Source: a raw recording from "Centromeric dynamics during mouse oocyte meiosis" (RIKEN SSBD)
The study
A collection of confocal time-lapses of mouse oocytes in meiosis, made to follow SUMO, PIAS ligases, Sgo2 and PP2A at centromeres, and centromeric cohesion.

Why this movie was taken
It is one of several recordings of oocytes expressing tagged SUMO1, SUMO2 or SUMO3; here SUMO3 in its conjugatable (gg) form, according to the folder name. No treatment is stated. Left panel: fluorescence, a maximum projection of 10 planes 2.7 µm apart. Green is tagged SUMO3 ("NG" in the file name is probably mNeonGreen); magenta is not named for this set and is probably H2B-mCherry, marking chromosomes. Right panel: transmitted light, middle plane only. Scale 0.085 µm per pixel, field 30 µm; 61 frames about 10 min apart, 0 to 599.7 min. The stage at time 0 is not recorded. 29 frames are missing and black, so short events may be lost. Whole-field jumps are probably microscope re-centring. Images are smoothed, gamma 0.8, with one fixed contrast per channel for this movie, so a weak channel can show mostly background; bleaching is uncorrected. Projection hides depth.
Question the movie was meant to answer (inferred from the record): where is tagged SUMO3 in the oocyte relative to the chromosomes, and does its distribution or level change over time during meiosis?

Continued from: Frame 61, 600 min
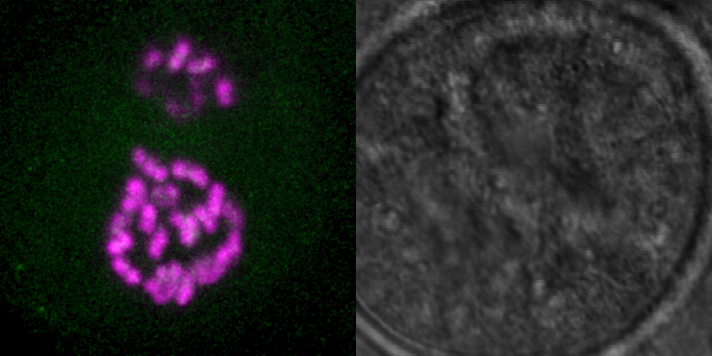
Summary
A mouse oocyte waits in prophase I until CDK1 activation opens the nucleus. Crossovers and cohesin then hold homologues together while kinetochores connect them to a spindle. In this movie the nucleus was intact, SUMO3-rich and had perinucleolar chromatin at 0–10 min. By 40 min the germinal vesicle had broken down, nuclear SUMO3 had dispersed and chromatin was condensing. By 110 min it formed compact bivalents, which by 140–180 min lay in an open belt, probably around the unlabelled spindle. From about 200 to 310 min individual bivalents were repeatedly repositioned, consistent with attachment correction. From 340 to 480 min they gathered more tightly, though spindle tilt may contribute, and at 540 min all 20 formed a probable face-on metaphase I plate. From about 430–480 min SUMO3 built up again on the chromosomes, reaching all 20 bivalents by 540 min. Paired lobes at 570 min were ambiguous. Two chromosome groups at 600 min make anaphase I likely, with separase freeing homologues while centromeric cohesion keeps sisters paired. Cytokinesis was not seen.

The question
Largely answered for chromosomes, not for centromeres. SUMO3 was strongly nuclear at 0 min, with a perinucleolar ring, chromatin-associated clumps and separate foci; the ring and nucleolar dots match endogenous SUMO in other mouse oocytes (PMC9194678). After breakdown it became mostly diffuse, probably through dilution. A thin coat over most chromatin at 40–50 min faded to weak spots on a few bivalents by 110–150 min, and a brighter separate body was seen until 150 min. From 180 to about 370 min no SUMO3 structure was distinguishable on chromosomes. The signal then rose: slightly above the depleted spindle-like zone at 430 min, above the cytoplasm at 480 min, and about 1.6–1.7 times the cytoplasm at 540–570 min. It was still on both chromosome groups at 600 min. The chromatin marker hardly changed, so crosstalk is an unlikely cause. At 460–510 min SUMO3 lay along whole elongated bivalents. At 540 min it was concentrated toward the middle of each face-on body, which could include centromeres, but without a centromere marker this cannot be decided. Free and conjugated SUMO3 look alike, cytoplasmic SUMO3 also rose, and bleaching is uncorrected.

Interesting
1. Chromosomal SUMO3 is lost after nuclear breakdown and regained before and during anaphase I. The late rise is well supported here, and three other SUMO3 oocytes and one SUMO2 oocyte from the same set also show one. In one SUMO3 oocyte and the SUMO2 oocyte it faded within about an hour or two of division. It could reflect renewed conjugation by ligases such as PIAS, reduced SUMO protease activity, or a growing tagged pool. Conjugation-deficient SUMO3, SUMO E1 inhibition added at metaphase, and endogenous SUMO2/3 staining with a centromere marker would separate these.

2. A SUMO3-rich body outlasted the nucleus (40–150 min), shrank from about 3 to 1 µm, and sat on or just off single bivalents. It could be a remnant of a nuclear body or of the nucleolus. Its presence is well supported, and a similar shrinking body appears in another oocyte of the set; its origin and continuity are not established. Frequent imaging with nucleolar and PML markers, and a conjugation-deficient SUMO3, would test this.

3. Bivalents kept changing neighbours for hours, then settled with larger ones mainly at the plate rim at 540–550 min (rank correlation of area with distance from centre about 0.5–0.7). Movement is certain in projection; size sorting is tentative, from one oocyte. It could reflect crowding or size-dependent pushing by microtubules. Elsewhere, inner chromosomes stretch earlier than outer ones (PMC12457643), as the two-lobed inner bivalents here from 310 min suggest. Three-dimensional kinetochore tracking with labelled microtubules, repeated across oocytes and with Aurora B/C inhibited, would separate sorting from attachment correction.

